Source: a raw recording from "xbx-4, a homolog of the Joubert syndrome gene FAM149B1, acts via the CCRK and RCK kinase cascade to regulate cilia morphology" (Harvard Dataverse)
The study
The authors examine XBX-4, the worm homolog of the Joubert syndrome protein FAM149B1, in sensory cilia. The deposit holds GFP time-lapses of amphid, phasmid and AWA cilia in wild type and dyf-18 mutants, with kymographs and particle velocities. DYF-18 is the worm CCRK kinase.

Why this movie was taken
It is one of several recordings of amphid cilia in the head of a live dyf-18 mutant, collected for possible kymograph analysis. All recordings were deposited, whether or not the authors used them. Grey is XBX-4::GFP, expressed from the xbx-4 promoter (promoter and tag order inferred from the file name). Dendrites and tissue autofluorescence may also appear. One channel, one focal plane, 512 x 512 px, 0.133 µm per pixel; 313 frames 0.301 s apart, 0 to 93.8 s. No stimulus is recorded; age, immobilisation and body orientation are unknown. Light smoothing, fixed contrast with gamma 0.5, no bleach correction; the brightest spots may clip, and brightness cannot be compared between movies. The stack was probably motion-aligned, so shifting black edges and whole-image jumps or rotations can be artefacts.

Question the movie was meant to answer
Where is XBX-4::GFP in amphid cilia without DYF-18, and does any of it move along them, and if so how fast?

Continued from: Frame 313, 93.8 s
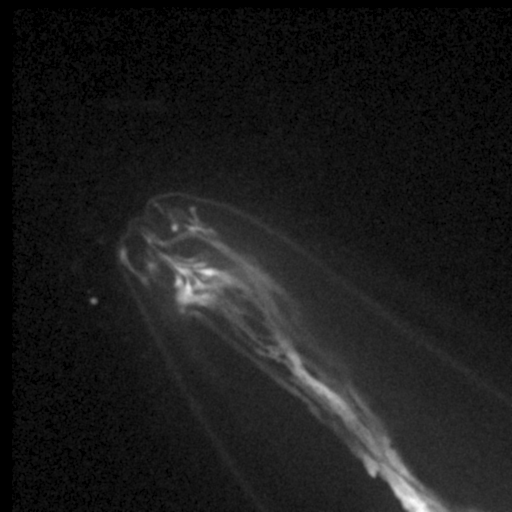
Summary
Amphid neurons send dendrites to the nose. There, kinesin-2 and dynein are known to carry IFT trains along the cilia, while the ciliary base controls entry. In this dyf-18 mutant, XBX-4::GFP filled the dendrites, concentrated in crowded endings about 10 µm behind the tip (probably ciliary bases and proximal cilia), and was weaker in processes reaching forward.

This pattern lasted from 0 to 93.8 s without remodelling, which fits an anchored pool or balanced exchange. The endings dimmed by about 22% over the first 79 s, partly in two drops near 29–34 s and 62–65 s that coincided with small nose shifts, and regained most of it when the section changed, so focus and photobleaching explain this better than emptying. The nose tissue shifted by fractions of a micrometre, including forward around 34–45 s and rearward by 64 s, probably through flexing. The head also crept forward around 5–10 s and 64–72 s and drew back around 52–56 s. At 79.4 s a depth or focus change brought other dendrites into view; a second step at 83.9 s went further the same way, and both were largely, not completely, reversed at 86.6–86.9 s. A stationary particle outside the worm dimmed and recovered with these steps, so they came from a different optical section, not from XBX-4 redistribution.

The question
The movie answers this partly. Without DYF-18, XBX-4::GFP lies in dendrites and, most strongly, in probable ciliary bases. Weaker signal ahead suggests some enters cilia, but no second marker confirms the boundary. The frames at 0.0, 33.7, 64.3 and 93.8 s show this best.

No moving particle stood out, so I cannot give a speed. Six processes followed at every time point from 0 to 79 s showed no track above noise; on the three checked for sensitivity, a train moving at about 0.8 µm/s would have shown if it had added roughly 10% to the local signal. Fainter trains, or trains hidden by overlapping cilia, remain possible. In one wild-type recording of the same set, a single process gave a faint forward track at about 0.6 µm/s, barely above noise, so the method can pick up such movement but the two genotypes cannot yet be compared. The interval from 79.4 to 86.9 s is unsuitable for measuring motion. Dendritic filling and bright endings also occur in the two wild-type recordings examined, so these features are not by themselves an effect of losing DYF-18.

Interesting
1. *A sensory ending in the nose.* The compact spot became a short process at 83.9 s, and by 93.8 s a thin process from the lip reached close to it. Another recording that appears to show the same head also has a short process there. It may be the ciliary base of another sensory neuron, with its cilium running to the lip. Confidence: moderate that it is a neuronal ending, low for its identity. Test with z-stacks, transition-zone and IFT markers, and neuron-specific labels.

2. *Contrast between endings and forward processes.* The forward processes reach only about a fifth of the endings' brightness here, and looked relatively brighter in the two wild-type recordings. XBX-4 could be retained at the base or restricted from cilia without DYF-18. Greater cytoplasmic volume, overlap, clipping of the brightest spots, depth or overexpression could also explain it. Confidence: low. Test with an endogenous tag, a volume marker, and photobleaching in both genotypes.

3. *Forked endings behind the nose spot.* Their branches persist through much of the recording and could belong to naturally branched cilia, other sensory endings, or structures altered by losing DYF-18. Confidence: high that they fork in projection, low for the cause. Branched endings beside an amphid also appear in one wild-type recording, so branching need not come from the mutation. Test with cell-specific membrane markers in wild type, mutant and rescued worms.

